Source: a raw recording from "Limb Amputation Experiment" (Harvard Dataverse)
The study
The authors image the ventral nerve cord of adult flies repeatedly over days through an implanted dorsal thoracic window. Here, ten implanted adult females were followed from day 1 to day 15: five intact controls and five with the left front leg amputated.

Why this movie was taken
It is one amputated fly from that collection (Act88F-Rpr/+; iav-Gal4/UAS-GFP). White is GFP in axons of chordotonal (proprioceptive) sensory neurons in the front-leg (T1) region; it reports structure, not activity. The leg was cut at the thorax-coxa joint after frame 1, on day 2 just before that day's stack (exact time unknown). Two-photon stacks were taken about daily under CO2; there are 15 frames, frame N being day N, spanning 13.9 days. Inferred orientation: anterior up, fly's left on image left. Field 272 x 181 µm, 0.472 µm/pixel. Each frame is a standard-deviation projection of 101 planes 1 µm apart (96 on day 5), aligned, so depth is lost. Contrast and gain are fixed, with no bleach correction. Remounting can change brightness and apparent shape, and bleaching or optical access can dim the signal, even on one side, in either group.

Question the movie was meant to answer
How do the GFP-labelled chordotonal axons on each side look over two weeks when one front leg is removed?

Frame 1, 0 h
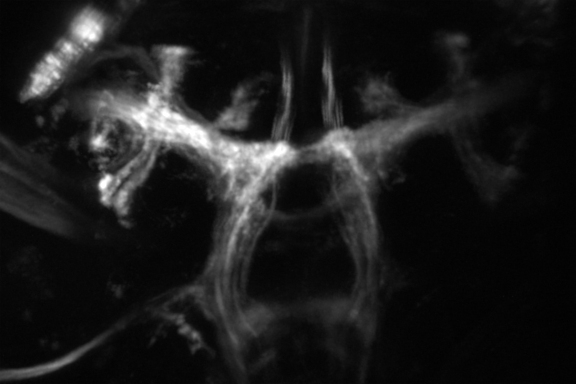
In this fly, mechanosensory neurons carry information about joint position, movement and vibration from the front legs into the first thoracic neuromere. Chordotonal cell bodies lie out in the leg, many in the femoral chordotonal organ, and their axons enter the cord to synapse on local and ascending circuits that help control posture and walking. iav-Gal4 drives GFP in these neurons, while Act88F-Rpr kills the indirect flight muscles, clearing the optical path from the dorsal window.

On day 1, before amputation, both sides have continuous axon tracts. Each front-leg bundle runs medially, gives off side branches and nears its partner at the midline. Thin paired fascicles extend toward the head, and longer tracts run posteriorly; some of these probably carry axons from other chordotonal organs, as may the fibre entering from the left further back.

The left bundle and its branches are already much brighter than the right, probably because of optical access or mounting, so a later side difference must be judged against this baseline.

Cutting the left leg will separate its axons from their somata. In other Drosophila sensory neurons, such axons undergo Wallerian degeneration, often within days. The right side serves as an internal, though imperfect, comparison.

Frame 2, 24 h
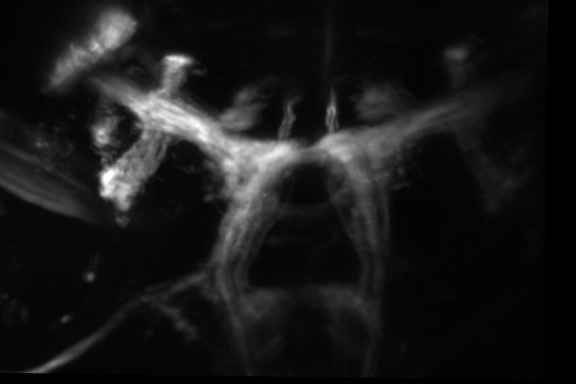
The left front-leg axons have now been cut off from their cell bodies, yet they still look structurally intact. The left bundle remains a continuous tract with distinct fascicles, its side branches persist, and I see no clear beading or gaps. That fits a scan made soon after the cut. Severed fly axons typically hold together for hours before breaking up: no new NMNAT arrives from the soma, the remaining supply decays, and dSarm then drives NAD⁺ loss and collapse. Some of this may already be starting here, but GFP fills the axon and would not report it. Sensory input from the leg should have stopped at once, even though its wiring remains visible.

The left bundle is somewhat dimmer, while its posterior side branch looks broader and less split. The head-directed fascicles look shorter and kinked on both sides, so remounting probably explains much of the change. This frame is best read as a near-immediate post-injury baseline.

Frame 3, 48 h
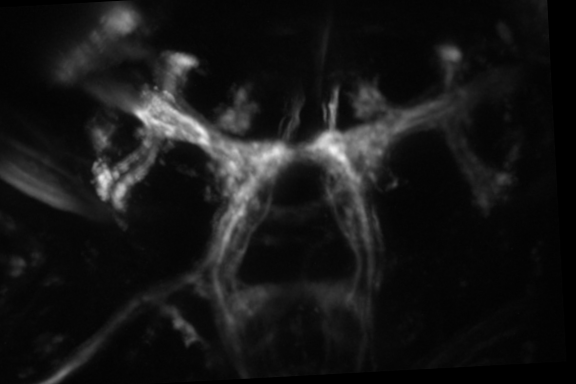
The severed left axons may be starting to break up, about a day after the cut. The front-leg bundle, smoothly streaked before, now looks grainier, with small rounded bodies along its anterior edge near the side branch, and the posterior branch has become lumpy. The stretch leading out to the leg has also dimmed. This would fit early Wallerian degeneration, in which dSarm-driven NAD⁺ loss lets calcium in, proteases cut the cytoskeleton and the axon swells into beads and then pieces.

The evidence is still tentative. Fine detail is sharper on the intact right side too, where the lateral branches are easier to see, so better optical access could expose texture that was blurred before. The split posterior branch was already split on day 1. The left bundle has not collapsed: bright strands still run toward the midline, and if fragments have formed, glia have not yet cleared most of their GFP. The posterior tracts remain continuous, probably including axons from other, uncut organs.

The left head-directed fascicle, about as bright as its partner on day 1, is now only about a quarter as bright. It may be losing signal from cut club axons, a few of which ascend from the front leg to the brain (PMC12048489). The difference had already begun to appear in the scan made soon after the cut, too early for breakup, so tilt probably contributes.

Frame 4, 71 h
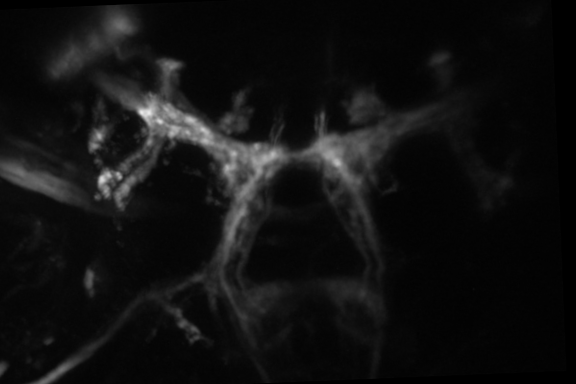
The severed left axons now look more convincingly as though they are fragmenting, about two days after the cut. The left front-leg bundle has coarsened into bright granules and short streaks, still lined up along its length from the branch point toward the midline, while its posterior side branch has gone from lumpy to clusters of rounded bodies. Better optical access is now a weaker explanation, because the intact right bundle is dimmer and less sharp, yet stays smooth and fibrous.

Beads and pieces with GFP still trapped inside, perhaps held in line by the nerve's sheath, would fit the breakup phase of Wallerian degeneration, with clearance still incomplete. Clearance can be faster elsewhere: after a front-leg cut, a taste neuron's severed axon leaves no visible GFP in the nerve cord at two days, unless flies lack the glial engulfment receptor Draper (PMC5565368). Glia are unlabelled here. The intact side dims at least as much as the left in this scan, so lower brightness cannot be read as clearance. The left posterior tract remains continuous and streaked, probably because it includes uncut axons from other organs.

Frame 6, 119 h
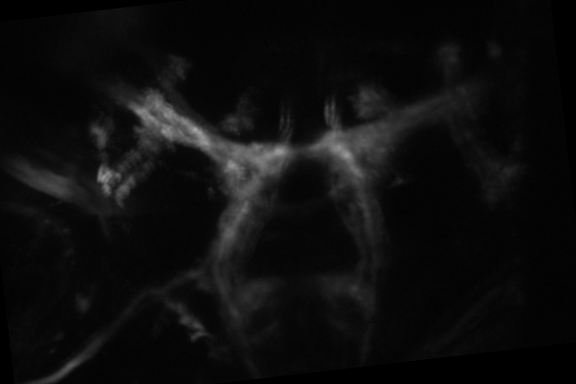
The severed left axons seem to be moving from breakup into loss of their remains, about three to four days after the cut. The anterior twig near the outer end of the left front-leg bundle loses its upright, capped shape at 95 h and keeps only about 6% of its 24 h signal by 119 h, while the left posterior tract keeps over 40%. The medial anterior tuft, twice as bright as its right partner on day 1, is now only about 0.6 times as bright. In the posterior side branch the stalks fade somewhat more than the clusters at their ends, so debris may persist longest in the terminal arbor. Glial engulfment and breakdown of GFP inside phagosomes would explain such uneven loss, though neither step is visible.

Optical access probably contributes, because the broad streaked band of tissue beside the end clusters also dims; it is not seen to join the cord and may be muscle. A shared optical loss would not easily drop the tuft below its partner, however, and in two intact flies from this dataset the left tuft stays the brighter one.

The left bundle dims at 95 and 119 h but remains streaked and, in its outer part, several times brighter than the right. Small granules are scattered around the branch at 95 h, but their disappearance by 119 h is unreliable because ripple-like motion distorts fine texture.

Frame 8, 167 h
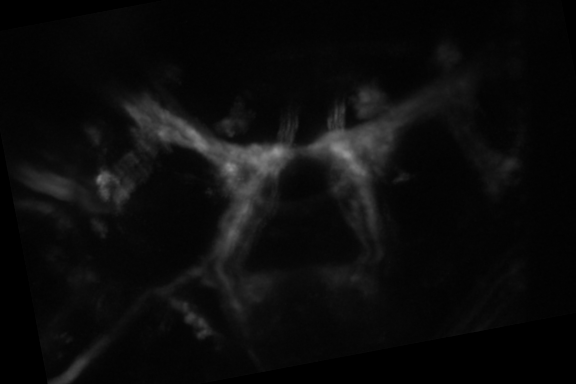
The severed left axons appear to keep losing their remains, about six days after the cut, and the loss is uneven. The anterior twig of the left front-leg bundle is down to a trace at both 143 and 167 h, while its right partner still stands. In the posterior side branch, the outer arm shrinks to a faint patch and the end clusters dim, with small rounded bodies around them at 143 h but not clearly at 167 h, when motion ripples the branch. That would fit fragments being engulfed and digested by glia, though neither step is visible.

Optical access explains this only in part. The streaked band of tissue beside the clusters stays about as bright up to 143 h while they dim, then dims itself by 167 h. But the left posterior tract and the right bundle near the midline change little between those two scans, so the fading is local to the cut side's branches and the tissue around them.

The left bundle remains continuous and streaked, so some GFP there may be slow-clearing debris or uncut axons from thoracic organs.

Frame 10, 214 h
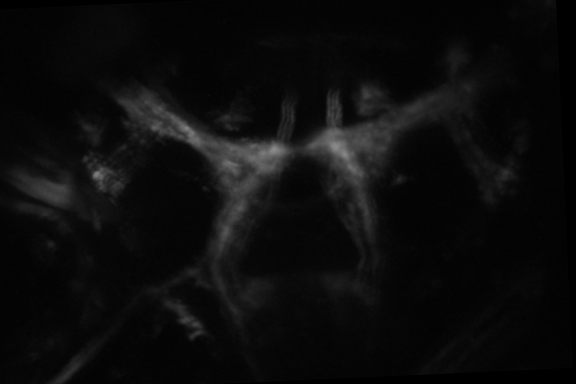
The severed left axons now persist as granular debris about eight days after the cut, and clearance looks slow. At 191 h the outer left front-leg bundle is packed with bright granules, rounded bodies surround its side branches, and the anterior twig's place is marked by a faint granular cluster, while the intact right bundle stays smooth. By 214 h most of these bodies and the twig's cluster are fainter or gone, and the posterior branch is a speckled end cluster on a faint stalk, part of the speckle being motion ripple. The streaked band of tissue beside it stays about as bright, which fits continuing loss, but focus or access may have changed locally: the sharper view at 191 h probably brought debris back into sight. The granules may be loose axon pieces or glial phagosomes; GFP cannot separate them.

The head-directed fascicles remain continuous threads on both sides, but the left is dimmer than the right, at about two-thirds and then two-fifths of its brightness, although the two matched on day 1. If the left one contained only cut leg axons it should have broken up. It probably carries axons from uncut organs and may have lost ascending axons of the cut leg.

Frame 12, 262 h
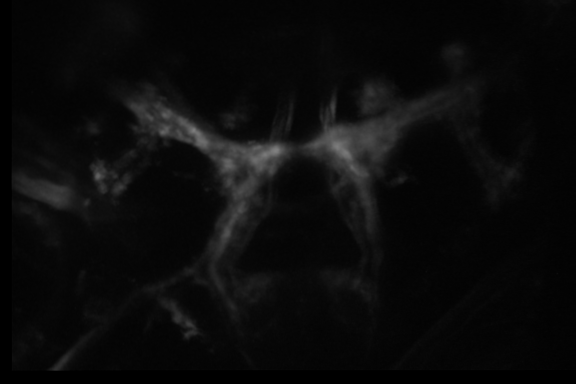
The severed left axons' remains are now being lost slowly and patchily, about ten days after the cut. In the posterior side branch, the end cluster is only slightly dimmer at 238 h, then is reduced to a few coarse clumps by 262 h; the outer arm's patch also fades, and the anterior twig is no more than a trace. The outer left front-leg bundle still looks clumpy, with dark gaps between bright pieces, while the intact right bundle stays smooth, although this texture shifts with focus from scan to scan. Glia may be digesting the last fragments, with the clumps being packed debris or phagosomes. The streaked band of tissue beside the branch dims by 262 h too, so part of this loss is probably optical.

In the fly wing nerve, severed-axon debris is cleared gradually over roughly five to ten days by glial phagocytosis (PMC10227080), so GFP left here at ten days may mean sluggish engulfment or digestion, or axons that were never cut. The left bundle's inner part and posterior tract change little, as expected if uncut axons contribute much of their signal. I see no regrowth, which would not be expected without somata.

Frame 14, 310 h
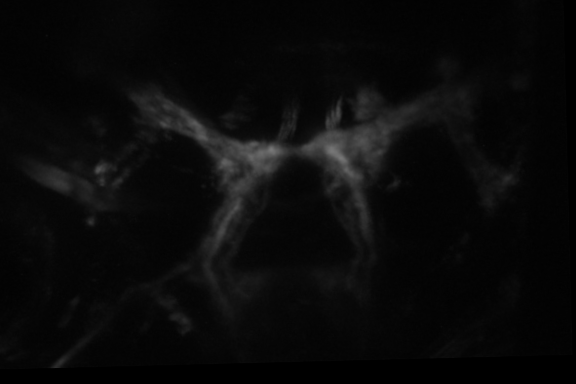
The severed left axons' remains still appear to be dwindling slowly, about twelve days after the cut. In the posterior side branch, the end cluster stays compact and fairly bright at 286 h, then shrinks to a small cap by 310 h, with two faint, broken rails marking the stalk. Glia may still be digesting this debris, and the rails could be residue along the branch's edges. The streaked band of tissue beside it also dims by 310 h, so the final drop may be only a poorer view.

The outer left front-leg bundle is dimmer than at 262 h, and its lead over the right has narrowed to about half its day 1 size; near the midline the two sides are now almost equal. That fits net loss of cut axons, but bleaching or access could contribute, and the outer lead also narrows in one intact fly from this dataset. The bundle looks smoother at 286 h and more streaked at 310 h, so focus affects its texture. Its remaining streaks may be trapped debris or uncut thoracic axons.

The posterior tracts and head-directed fascicles persist on both sides, the left fascicle at about a third of its partner's brightness.

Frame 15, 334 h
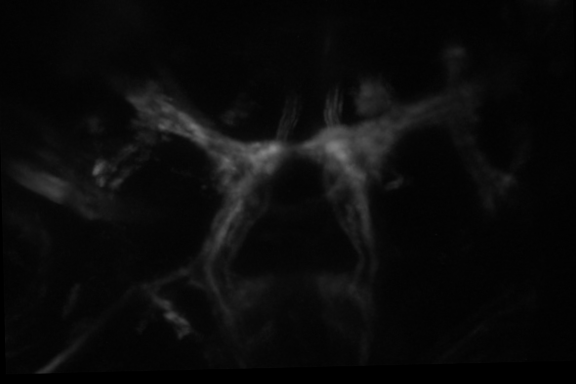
The severed left axons' remains changed little over this last day, about thirteen days after the cut, so any remaining clearance is slow. In the posterior side branch, the end cap persists and the two broken rails of the stalk are slightly clearer. Severed axons without somata should not rebuild, and uncut fibres further back and on the right also brighten, so better optical access is the likelier cause. In two intact flies from this dataset the same left branch is still prominent on the last day, so its reduction to a cap here fits the amputation.

The left front-leg bundle remains a streaked, continuous tract. Near the midline it no longer outshines the right, and in its outer part a lead of about five-fold on day 1 is now about three-fold. That fits partial loss of cut axons, with debris glia have not digested and probably uncut thoracic axons making up the rest, though bleaching or access may contribute.

The posterior tracts persist on both sides. So do the head-directed fascicles, but the left one is only about a third as bright as the right, and the left medial tuft likewise. The relative loss on the cut side is therefore not confined to the bundle and its outer branches.

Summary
Front-leg chordotonal neurons sense joint movement and vibration and send axons into the first thoracic neuromere. Cutting the left leg just before the 24 h scan removed their somata and, with them, the axons' supply of survival factors. The left axons still looked intact at 24 h. By 48-71 h the bundle and posterior side branch looked beaded or granular, consistent with Wallerian degeneration, although focus affected this texture. At 95-119 h the outer anterior twig collapsed to about 6% of its 24 h signal and the medial anterior tuft fell below its right counterpart. The twig was a trace by 143 h, with a faint granular cluster back briefly at 191 h, and the posterior branch dwindled to an end cap by 310-334 h. The left head-directed fascicle dropped to about a third of its partner's brightness. Glia probably cleared the debris, but they were unlabelled. A continuous left bundle remained at 334 h, as did the posterior tracts and both fascicles, probably because many of those axons came from uncut organs. Dimming on both sides was partly bleaching or optical access.

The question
The movie answers this partly. The intact right side dims two- to four-fold but keeps its smooth bundle and its side branches through 334 h. The left side resembles its day 1 form at 24 h, turns granular around 48-71 h, then loses signal unevenly, mostly from its side branches. The bundle does not simply lose its day 1 lead: near the midline the lead goes, from 1.7-fold to about equal, but in the outer part it only narrows, from about five-fold to three-fold. The clearest evidence is the medial anterior tuft, which goes from 2.3 times to 0.3 times the brightness of its right partner. In two intact flies the left tuft stays brighter throughout, and in three other amputated flies it falls as it does here. The posterior branch also stays prominent in both intact flies. The outer twig is weaker evidence, since it fades late in one intact fly, though here it goes days earlier. The movie cannot show when axons broke, whether the surviving signal is debris or living axon, or how much loss is optical.

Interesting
First, loss differs between branches: the two anterior ones fade strongly while the posterior end cap lasts to 334 h. Debris may clear at different rates, or the cap may include uncut axons. I am moderately sure of the difference, less of its cause. Label glia and femoral chordotonal subtypes separately, and repeat in draper mutants.

Second, the left bundle stays continuous about thirteen days after the cut. A leg taste axon cut the same way is gone from the cord in two days (PMC5565368), and wing-nerve debris clears over roughly five to ten (PMC10227080). It may contain uncut thoracic axons or uncleared debris. The persistence is clear, its source is not. Label leg neurons alone, or photoconvert them before amputation; dSarm mutants would show what intact severed axons look like.

Third, the head-directed fascicles match on day 1, but from 48 h the left is usually a quarter to two-fifths as bright, while both stay matched in an intact fly. A few club axons ascend from each front leg to the brain (PMC12048489), so their loss beside surviving uncut axons would explain a dimmer but unbroken thread. I am only moderately sure, because tilt changes how much of each thread is seen and the difference had begun at 24 h. Label club neurons alone and follow both fascicles into the neck.

A bright elongated body beside the left outer bundle fades from 0 h and is gone by 119 h. Similar bodies fade in intact flies too, so it is probably not a sign of injury.

